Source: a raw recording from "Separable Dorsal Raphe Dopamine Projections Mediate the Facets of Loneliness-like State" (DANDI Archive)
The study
The authors image central amygdala neurons in freely moving DAT-Cre mice whose dorsal raphe dopamine neurons express the red-light-gated channel ChrimsonR or tdTomato (control). A session is 5 min exploring a three-chamber arena, then 10 min with an unfamiliar juvenile mouse under one cup and a new object under another. Sessions are run group-housed, with or without red light on the dopamine axons in the amygdala, and after 24 h of isolation.

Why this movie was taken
It is one of many sessions, not chosen for what it shows. Male C400 (ChrimsonR, intermediate rank), group-housed, stimulation session. One-photon miniature microscope through a GRIN lens; neurons express GCaMP7f and brighten when active. Left: spatially filtered fluorescence. Right: change from each pixel's 25th percentile in this clip, so steady signal is removed. An outer ring may be the lens rim, which can flicker with motion; dark halos round active cells come from the filter. Already motion-corrected by the authors. 200 frames, 0.3 s apart (6 raw frames averaged), 0-59.7 s, starting 7.9 min into a 16 min recording, by protocol with juvenile and object present. Red-light pulse and approach times are not given; no behaviour is shown; scale not recorded; orientation may be rotated or mirrored.

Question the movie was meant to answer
How do dorsal raphe dopamine input and social isolation affect the way amygdala neurons represent social and non-social stimuli? Within this clip: which places change in brightness, when, and do they change together?

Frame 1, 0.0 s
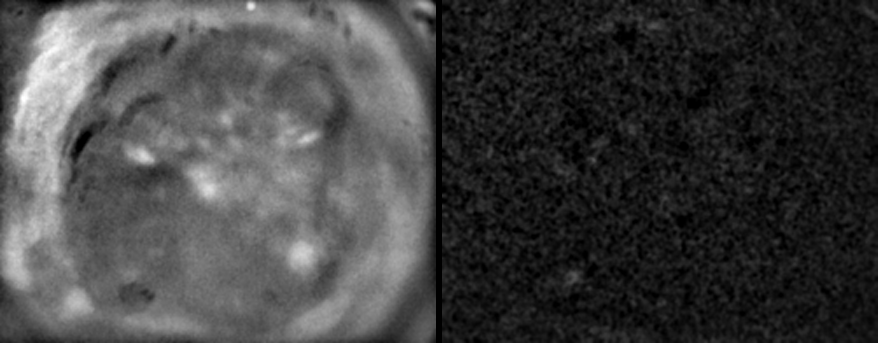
Central amygdala neurons, most of them GABAergic and known from other work to inhibit one another, integrate sensory and state signals and pass them on to brainstem and forebrain targets that set arousal, approach and avoidance. Spikes admit calcium through voltage-gated channels and GCaMP7f brightens within a fraction of a second, then fades over roughly a second as calcium is cleared, so a long glow implies repeated firing. Dorsal raphe dopamine axons enter this network; ChrimsonR lets red light drive them. Dopamine acts through slower G-protein-coupled receptors, so it may shift excitability and gain, and some of these neurons can also release glutamate, which would act faster. The experiment asks whether that input, or isolation, changes which neurons respond to the juvenile and the object.

At this moment the imaged population is close to its own baseline. The compact bright bodies across the middle of the lens field and near its lower edge are almost absent from the change signal, so their glow is mostly steady: tonic calcium, strong expression or out-of-focus tissue could each explain it. Only one small site low in the field, and perhaps a weaker one near the centre, rise slightly, probably modest or decaying activity in single cells. No network-wide event is under way.

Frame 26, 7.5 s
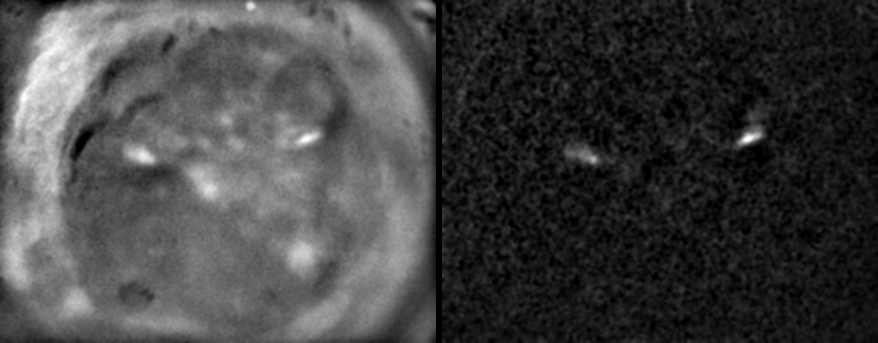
Amygdala neurons are firing one after another at scattered places. A compact mid-field neuron flashes first at 4.5 s and loses half its signal within about 0.7 s, as expected of a few spikes followed by clearance; a weaker rise beside the steady central body overlaps it. On the left, the far end of the elongated body brightens from 4.2 to 5.4 s while its compact end sits below baseline, so the body probably contains two cells. The compact end then climbs from 6.3 s, peaks at 6.9 s and is already fading when a neuron on the right goes from baseline at 7.2 s to a strong burst at 7.5 s.

The right neuron follows the left one by a second or so, so one synchronous input is unlikely to have started both; separate inputs or chance would do. The lens rim flickers from about 2.4 to 6.3 s, probably with head movement, but the field shifts by only a small fraction of a cell's width, too little to produce these compact rises. Without pulse or approach times, neither dopamine input nor the juvenile can be credited.

The standing glow of these two bodies, which I had read as mostly steady, carries large transients.

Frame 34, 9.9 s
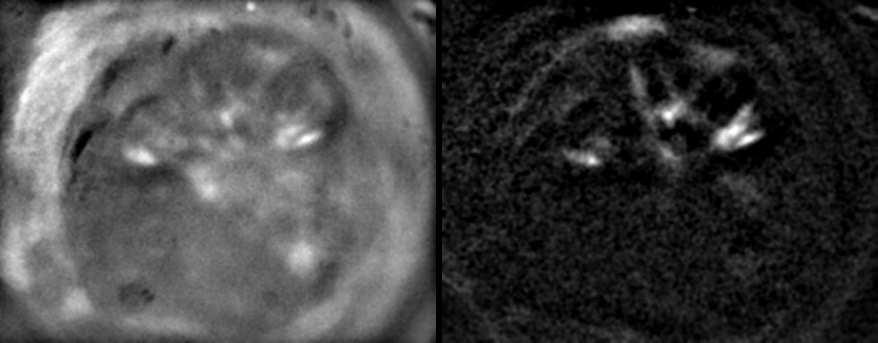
A group of amygdala neurons in the upper half of the field is now recruited together. From 9.6 to 9.9 s a central cluster, a narrow streak above it and a second elongated body beside the active right neuron all brighten, with blurred rises, including a patch at the upper rim, probably from out-of-focus cells or neuropil. Onset within a few hundred milliseconds suggests a shared excitatory drive or a common release from inhibition. The lower field stays almost silent, so the recruitment is regional. The steady bright bodies neither shift noticeably nor change sharpness, and similar shifts near 4-5 s raised neither streak nor patch, so movement is a poor explanation.

Before this, the right neuron peaked near 7.8 s and faded slowly, implying continued firing, while the left site faded by 8.4 s and rose again from 9.0 s. Their separate courses make the sudden shared rise stand out. In slices, light on dorsal raphe dopamine axons evokes fast glutamate currents in most central amygdala neurons tested (PMC4752823), so that input could act this quickly. Juvenile contact and arousal remain possible too, and none can be assigned here.

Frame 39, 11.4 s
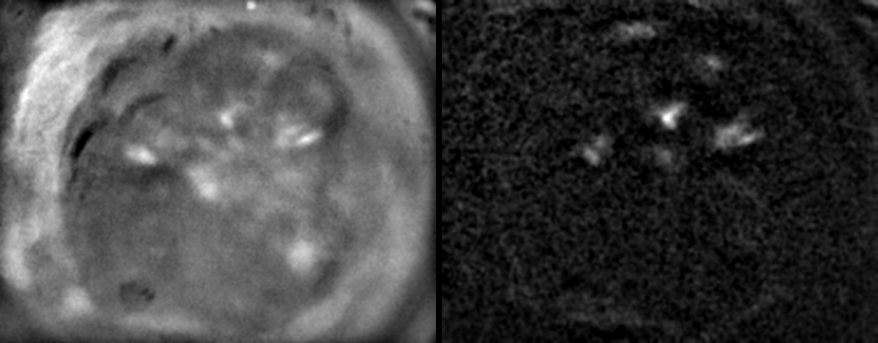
The shared event is breaking up into separate decays, with the neurons leaving it at different rates. The central cell or cluster peaks at 10.2 s and keeps about three fifths of its signal at 11.4 s, so it has become the strongest site. Calcium cleared after a single burst should have dropped more by now, so it probably kept firing. In the right pair, the neuron recruited at 9.9 s loses half its signal in under a second, while its already active neighbour fades more steadily. On the left, the far end of the elongated body loses signal, but a small neighbour above the compact end keeps rising to 10.8 s and persists, leaving two adjacent spots that are probably separate cells. A weaker site below the centre peaks near 10.2 s and fades.

A common trigger could have started these cells, with their own excitability or local inhibition setting how long each fired. The streak fades within about a second, as calcium would after a short burst, while the upper-rim patch declines smoothly over several seconds. Jitter would not leave such tails, so both are probably neuropil or out-of-focus cells that joined the event. The lower field remains quiet.

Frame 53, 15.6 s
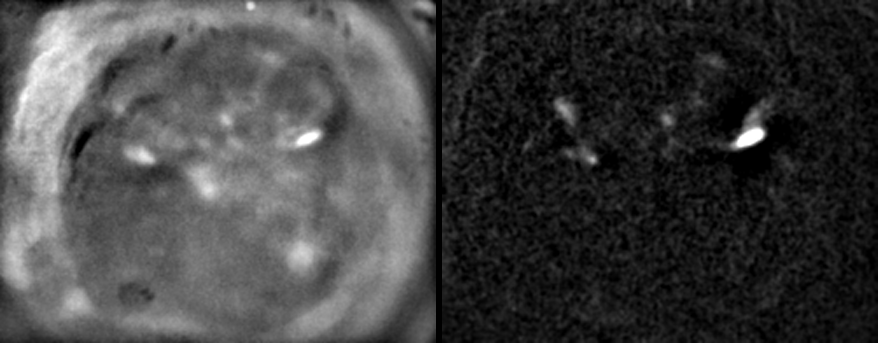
The amygdala neurons have moved from a shared event to firing one after another. The left elongated neuron fires a new burst between 12.0 and 12.9 s, then fades through 15.6 s; faint rim arcs at its onset suggest movement, but so strong and compact a rise is probably real calcium entry. A previously quiet site above it brightens by 15.0 s and holds. The right elongated neuron, almost back to baseline, then erupts between 15.0 and 15.6 s into the strongest transient so far, probably a dense spike burst. The wedge beside it could be a process, a neighbouring cell or scattered light.

The central site declines over about four seconds, more slowly than clearance alone, so its firing probably tapered. The right neuron's fainter partner disappears at 15.6 s, but the filter's dark halo could hide it, so inhibition cannot be inferred. These staggered onsets favour cell-specific inputs or local inhibitory competition over one synchronous drive, though slow dopamine modulation could still bias excitability.

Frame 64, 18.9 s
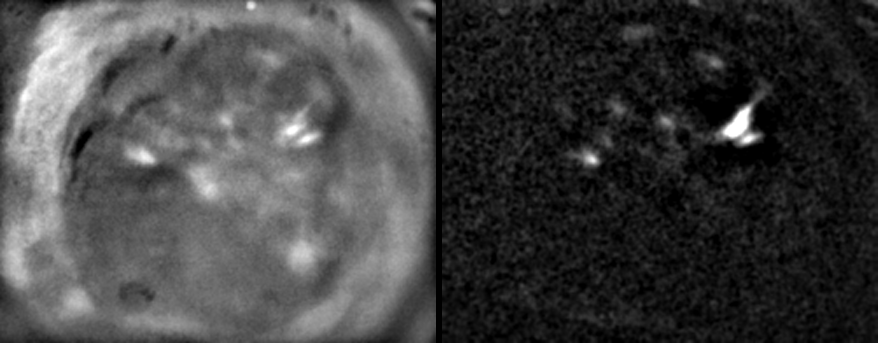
Activity in the right pair passes from one neuron to its neighbour. The right neuron stays bright for nearly three seconds after its burst, longer than clearance from a single burst would take, so it probably kept firing while tapering. Its partner, near silent through 18.0 s, begins to rise at 18.3 s and erupts by 18.6-18.9 s. The two bodies are now clearly separate, with different onsets. The partner has a tapering extension, probably a proximal dendrite sharing in the calcium rise, though an overlapping cell remains possible. The earlier wedge lies close to it but faded before the partner fired, so its source is unresolved. The lower neuron's final dimming may be exaggerated by the filter's halo.

On the left, the site that brightened at 15.0 s fades over the next two seconds, and the compact end of the elongated neuron fires a fresh burst from 17.4 to 18.0 s. The upper site, the streak and the rim patch rise weakly at 17.4-17.7 s, so this burst starts with a small regional recruitment. The right pair's succession fits staggered inputs or local inhibition and rebound; in slices, one lateral central amygdala neuron can halt a neighbour's firing, sometimes followed by rebound (PMC5364643). The sequence cannot distinguish these or implicate dopamine.

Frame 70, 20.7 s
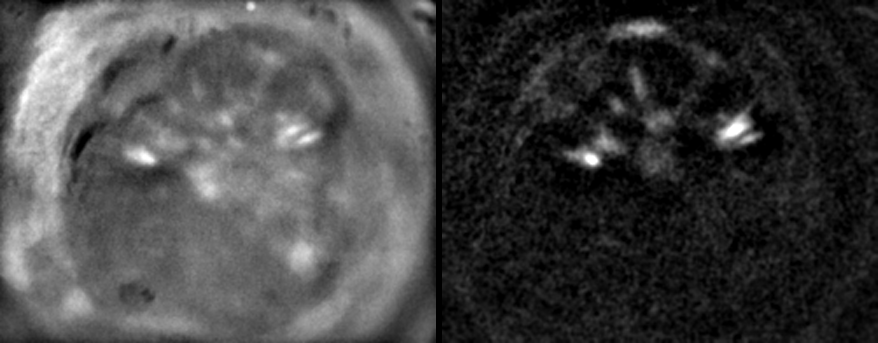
A second regional recruitment is beginning in the upper amygdala field while the right pair is still coming down from its own bursts. The right partner neuron loses about two fifths of its signal by 19.8 s, then stops falling and holds through 20.7 s, so it probably keeps firing. Its lower neighbour also persists, so the two overlap in activity after their staggered onsets.

The left elongated neuron dims to 19.8 s, then climbs steeply at 20.4-20.7 s with the small neighbour above it. The narrow streak, a broadened central glow and a diffuse patch below it rise with them, while the lower field stays silent. Much of this set was active at 9.9 s, so these sites may share an input that returns, perhaps arousal-related.

The upper-rim patch brightens again too, building over about a second while the field barely shifts and the steady bodies stay equally sharp. Its return with the same cells makes movement a weak explanation and favours neuropil or out-of-focus cells in the same recruitment. Dopamine's role remains undetermined.

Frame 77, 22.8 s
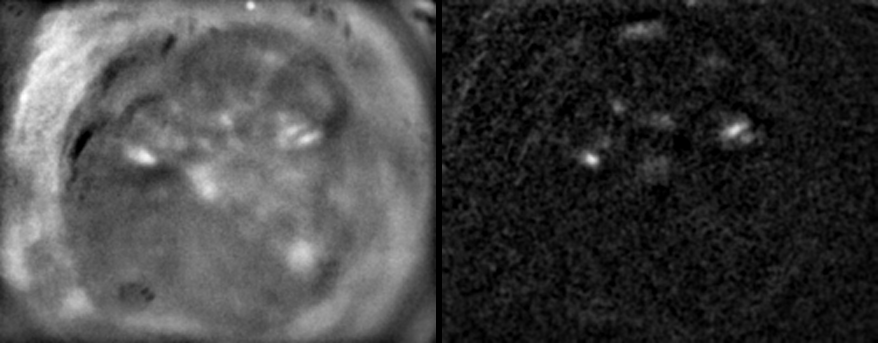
The second recruitment was brief: the upper amygdala neurons reach their strongest joint signal around 21.0-21.3 s, then drift back toward baseline without a new burst. The left elongated neuron keeps more than half its signal at 22.8 s, slower than clearance alone, so its firing probably tapers. The small neighbour above it falls to about a third, again suggesting a separate cell or a drive that ends sooner. On the right, the partner neuron declines more slowly and is still well above baseline four seconds after its onset, so it probably kept firing at a falling rate.

The central site, dominant after the first event, stays weak this time. A returning common input may therefore reach overlapping cells but engage them to different degrees, depending on their excitability or local inhibition.

The streak halves within about half a second of 21.0 s, as after the first event, while the rim patch fades over some two seconds. These repeatable decays look like calcium being cleared from fine processes or deeper cells. A small site left of the streak and the diffuse patch below centre outlast it. The lower field stays almost silent.

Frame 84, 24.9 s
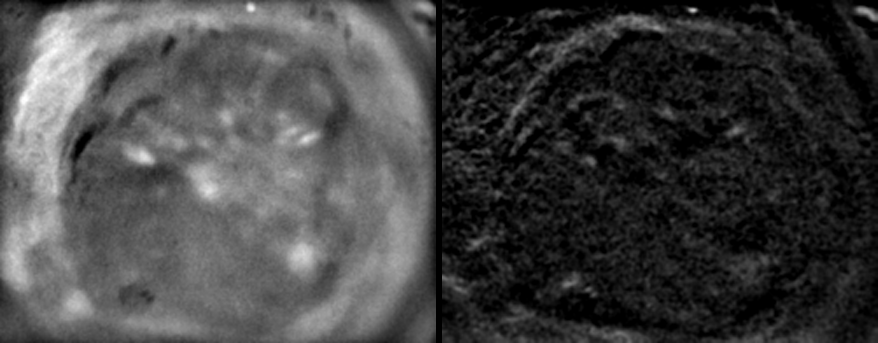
The amygdala population is returning to quiet as the remaining neurons stop or slow their firing and clear calcium. The left elongated neuron fades from 23.1 s to a faint trace at 24.9 s. At its far end, away from the small neighbour seen at 21 s, a separate spot rises from 23.1 to 23.7 s and then fades while the compact end keeps dimming. It behaved on its own near 5 s as well, so it is probably another cell rather than a process. The right pair dims together, the partner to about a fifth of its peak by 24.9 s, six seconds after its eruption, so its long tail of firing is probably ending. The central and small upper sites also weaken.

Rim arcs spread from 24.3 s and are strong by 24.9 s, with thin curved edges inside the field. Movement or focus shift probably produces these and may exaggerate the final dimming. One low-field spot glows from 23.1 s, before the arcs, so it is probably a weakly active cell; the others beside it arrive with the motion. The motion brings no large compact transients, which strengthens the case that the earlier bursts were neuronal and weakens any simple link between movement and recruitment.

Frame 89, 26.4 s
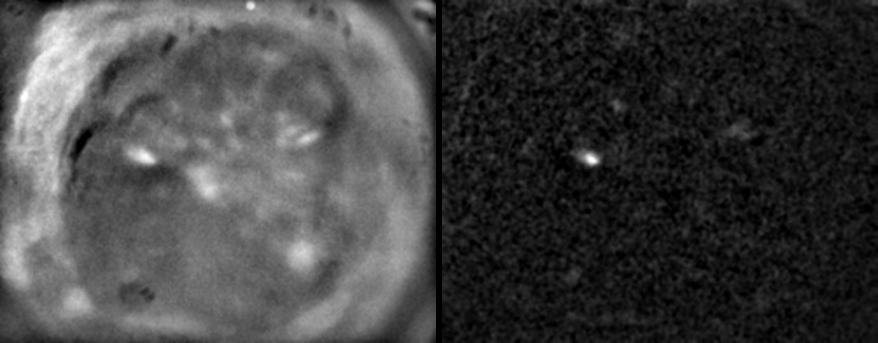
The left elongated neuron fires a new burst, this time almost alone. Its residual glow stays low through 25.8 s, then climbs steeply at 26.1 and 26.4 s, as expected if a run of spikes loads calcium faster than the cell clears it. The rise is concentrated in the compact end that kept a faint trace, and the far end barely changes, so one soma probably accounts for it.

A small site above it brightens weakly from 25.8 s, while the right pair keeps only a low residual signal and the central site is silent. This neuron therefore also fires outside the regional events, favouring private input or high excitability. The rim arcs largely collapse by 25.2 s, before the burst, so motion is an unlikely cause.

One low-field spot outlasts the strong motion and is fading by 26.4 s, so it is probably a small, real transient in a low-field cell.

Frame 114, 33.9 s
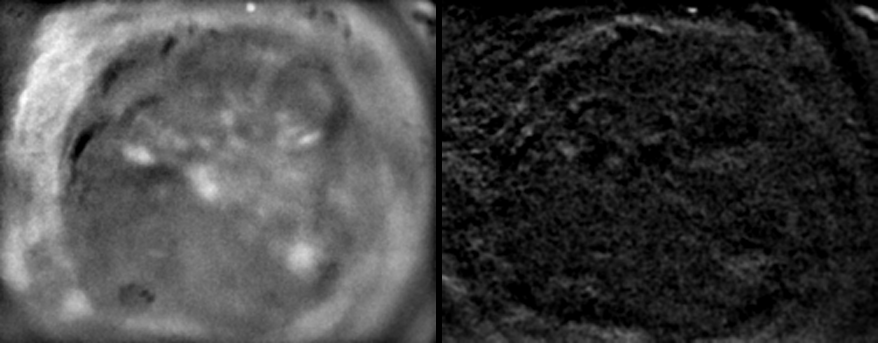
The upper amygdala drifts into quiet after activity passes from the left elongated neuron to a cell on its inner side, toward the centre. The elongated neuron is still bright at 27.6 s and fades to a trace by 30.0 s, slower than clearance after one burst would predict, so it probably kept firing at a falling rate. The inner cell starts at 27.6 s, peaks at 28.2 s, rises again at 30.0 s and by then outshines it. It lies apart from the neighbour active near 11 and 21 s, which stays dark, so the left cluster holds several cells. The mid-field neuron that flashed at 4.5 s and the right partner lift weakly with it at 27.9-28.2 s, so a small shared input is possible.

The inner cell weakens slowly and is still faintly visible at 32.7 s. A small site between the central and low right bodies rises weakly, peaking near 29.7 s, probably one modestly active cell.

By 33.9 s rim arcs and fine texture spread across the field, but the cell at the far left end has been brightening since 33.3 s, before the arcs, and is probably firing again. As at 24.9 s, motion alone does not recreate the strong bursts.

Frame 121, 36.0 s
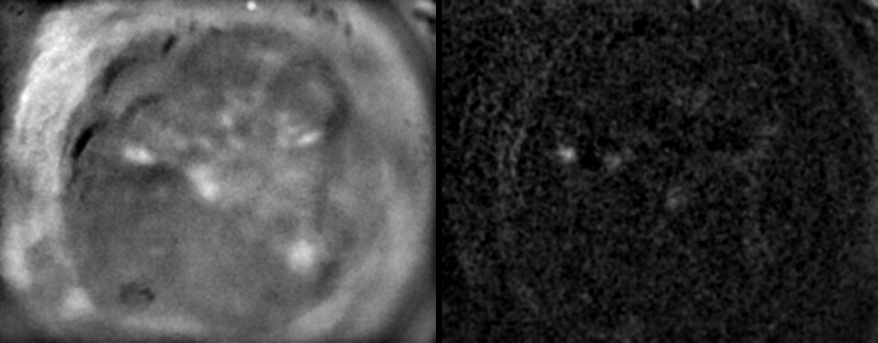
Two cells flanking the left elongated neuron become active together while that neuron itself is silent. The far-left cell and the inner cell both climb through 34.5 s, so they may share an excitatory input or a release from inhibition. The inner one peaks around 34.5-34.8 s and fades by 36.0 s, while the far-left one builds to 35.4 s before dimming. That rise over about two seconds suggests accumulating spikes rather than one dense burst. The compact body between them falls below its baseline, lowest near 35.7 s. Movement is present but far too small to create two bright spots and a dark gap, so these are probably three cells. The middle neuron's dip could be calcium left by earlier firing finally being cleared, or inhibition from its neighbours, though the filter's halo round active cells may deepen it.

A weak site below and beside the central body strengthens by 35.4 s and remains at 36.0 s, probably one modestly firing cell. The right pair stays quiet, so recruitment is local.

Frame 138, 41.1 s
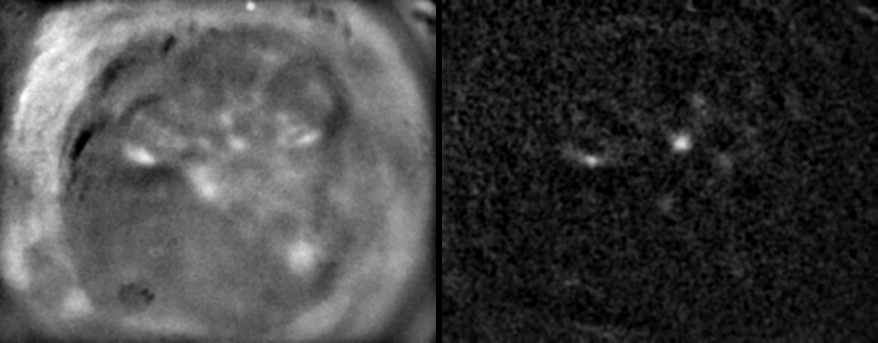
The upper amygdala falls silent, then a small group fires with the mid-field neuron in the lead. The two cells flanking the left neuron fade from 36.0 s, and the field is near baseline by 38.4-39.3 s, so firing there has slowed or stopped and calcium has been cleared. The same two flanking cells rise weakly together again at 39.6-40.2 s, which makes a shared input more likely. Then the mid-field neuron, only weakly active at 37.5 s, goes from near baseline at 40.2 s to the brightest site at 41.1 s, an onset that suggests a dense burst. It lies just below the central site of the 9.9 s event, which stays silent, so this is a different cell, the one that flashed at 4.5 s.

The left elongated neuron rises alongside it from 40.8 s, between its two flanking cells, which are dimming. Weaker rises appear above, below and beside the mid-field neuron, while the right pair stays nearly quiet. A largely new set of cells is therefore recruited, sharing the left neuron with earlier events. Three distinct spots on the left with different onsets support three cells.

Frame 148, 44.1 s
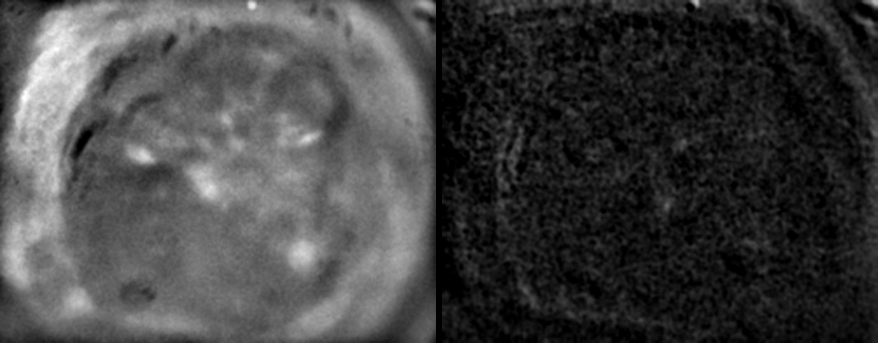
The group breaks up within about three seconds as its neurons slow or stop firing and clear their calcium at different rates. The left neuron has lost most of its signal by 42.3 s. The mid-field neuron falls more slowly, halving by about 43.2 s and reaching a trace near 44.1 s. After its smaller rise at 4.5 s it lost half its signal in about 0.7 s, so it probably kept firing this time, and the same cell receives or sustains drive of variable duration.

Two small sites above it are clearest at 42.6 s, with the rim quiet, then fade by 43.2 s, which suggests a weak, brief secondary activation.

By 44.1 s movement arcs appear. A faint site below and beside the steady central body returns from 43.8 s, before the arcs, and so small a shift should scarcely change it, so weak firing there is the better reading. No strong neuronal recruitment accompanies the movement.

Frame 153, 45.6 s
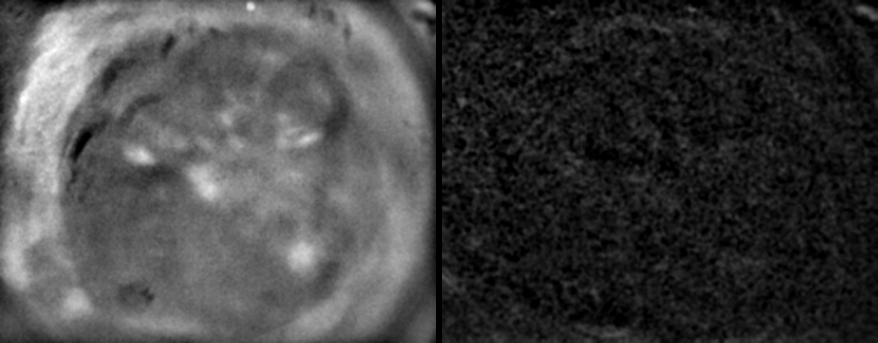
The upper amygdala neurons settle into a quiet state, with no new burst after the mid-field neuron's decay. The cells that fired strongly earlier, the left neuron and right pair included, stay near baseline, while the compact bodies keep their steady glow. The silence therefore reflects little firing rather than loss of the cells from focus, although sparse single spikes could go undetected.

Movement subsides quickly, with the rim arcs mostly gone by 44.7 s. Two very faint sites, the mid-field neuron and the one beside the steady central body, still show at 45.0 s and weaken by 45.6 s. They outlast the motion, so weak residual calcium is likely, but the signal is small.

Pauses like this, also seen near 38-39 s, suggest that strong drive reaches these cells intermittently. They do not show whether dopamine, social contact or arousal controls it.

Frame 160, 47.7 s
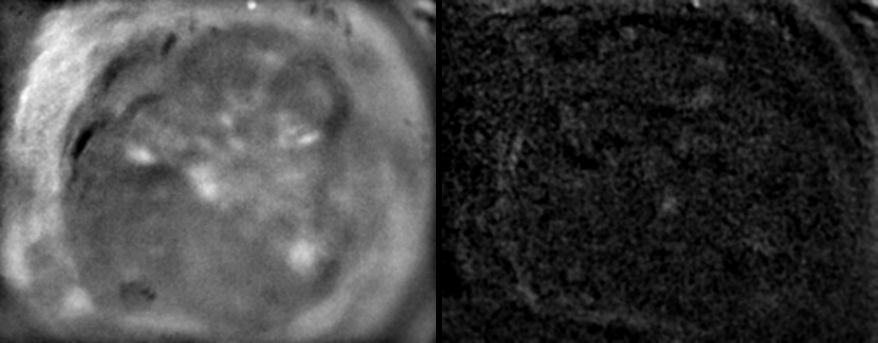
One neuron just below and beside the steady central body probably fires a modest run of spikes while most of the amygdala around it stays quiet. It rises from 46.2 s to a peak near 47.4 s before dimming at 47.7 s. Such a slow, small rise fits a few accumulating spikes better than a dense burst. It is already clear at 46.8 s, when the rim is still quiet, and movement arcs arrive only from 47.1 s, so image shift is a poor explanation for the onset, although it could alter the peak.

Two distant sites lift weakly before the arcs: the upper left one that fired at 15 s, and the low-field one, both clearest at 46.5-46.8 s. They are probably brief, sparse firing. Other faint patches in the upper field appear together with the arcs, so they are not convincing recruitment. The right pair does not join, and the left neuron sinks slightly below its baseline from 46.2 s, so this weak activity is scattered rather than the start of another regional event.

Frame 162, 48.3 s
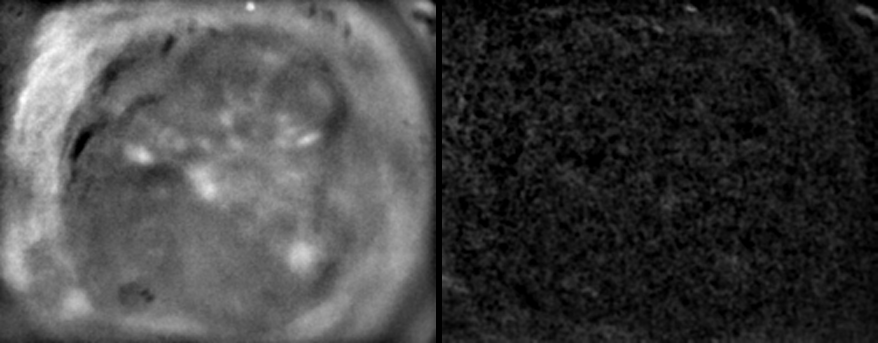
The one weakly active neuron stops or slows its firing and clears its calcium, leaving the amygdala population at baseline. The site below and beside the central body dims from 47.7 to 48.0 s and is barely above the noise at 48.3 s, a fall over about a second from its 47.4 s peak that fits GCaMP7f decay after a few spikes.

The rim arcs and faint upper patches collapse together by 48.0 s, while this site still shows a trace. That supports movement as the source of the patches and calcium as the source of the site, although the end of movement may exaggerate its dimming.

The left body and right pair remain silent, with their steady glow intact, so the weak activity did not spread into a regional event. Such local firing is evidently not enough to recruit these neighbours here, but what withholds stronger drive is not visible.

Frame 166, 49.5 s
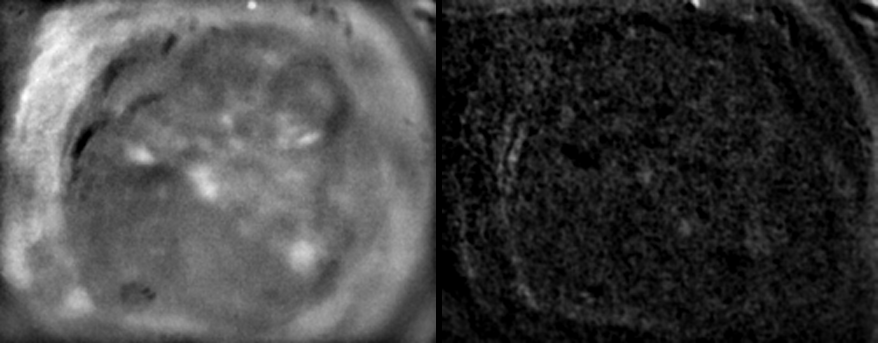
The amygdala population stays quiet, and the left elongated neuron remains at the low end of its own range. A dark patch sits over its body from 48.3 to 49.5 s, including 48.6-48.9 s when the rim is quiet, so movement alone is a poor explanation. Its standing glow remains bright, which means the cell is still in focus. It reached a similar low level from 2.4 to 6.0 s, before any of its bursts, so bleaching is unlikely. Probably the cell has had time to clear calcium, and some of its usual glow reflects frequent firing. Active inhibition could also contribute, and the signal cannot separate them.

By 49.5 s faint spots appear on the steady central body and between it and the low right body. The first emerges as rim arcs strengthen from 49.2 s, so image shift could create it. The second is compact, away from a bright edge and at the place that rose at 29.7 s, so it is probably the same cell firing weakly. The right pair remains silent.

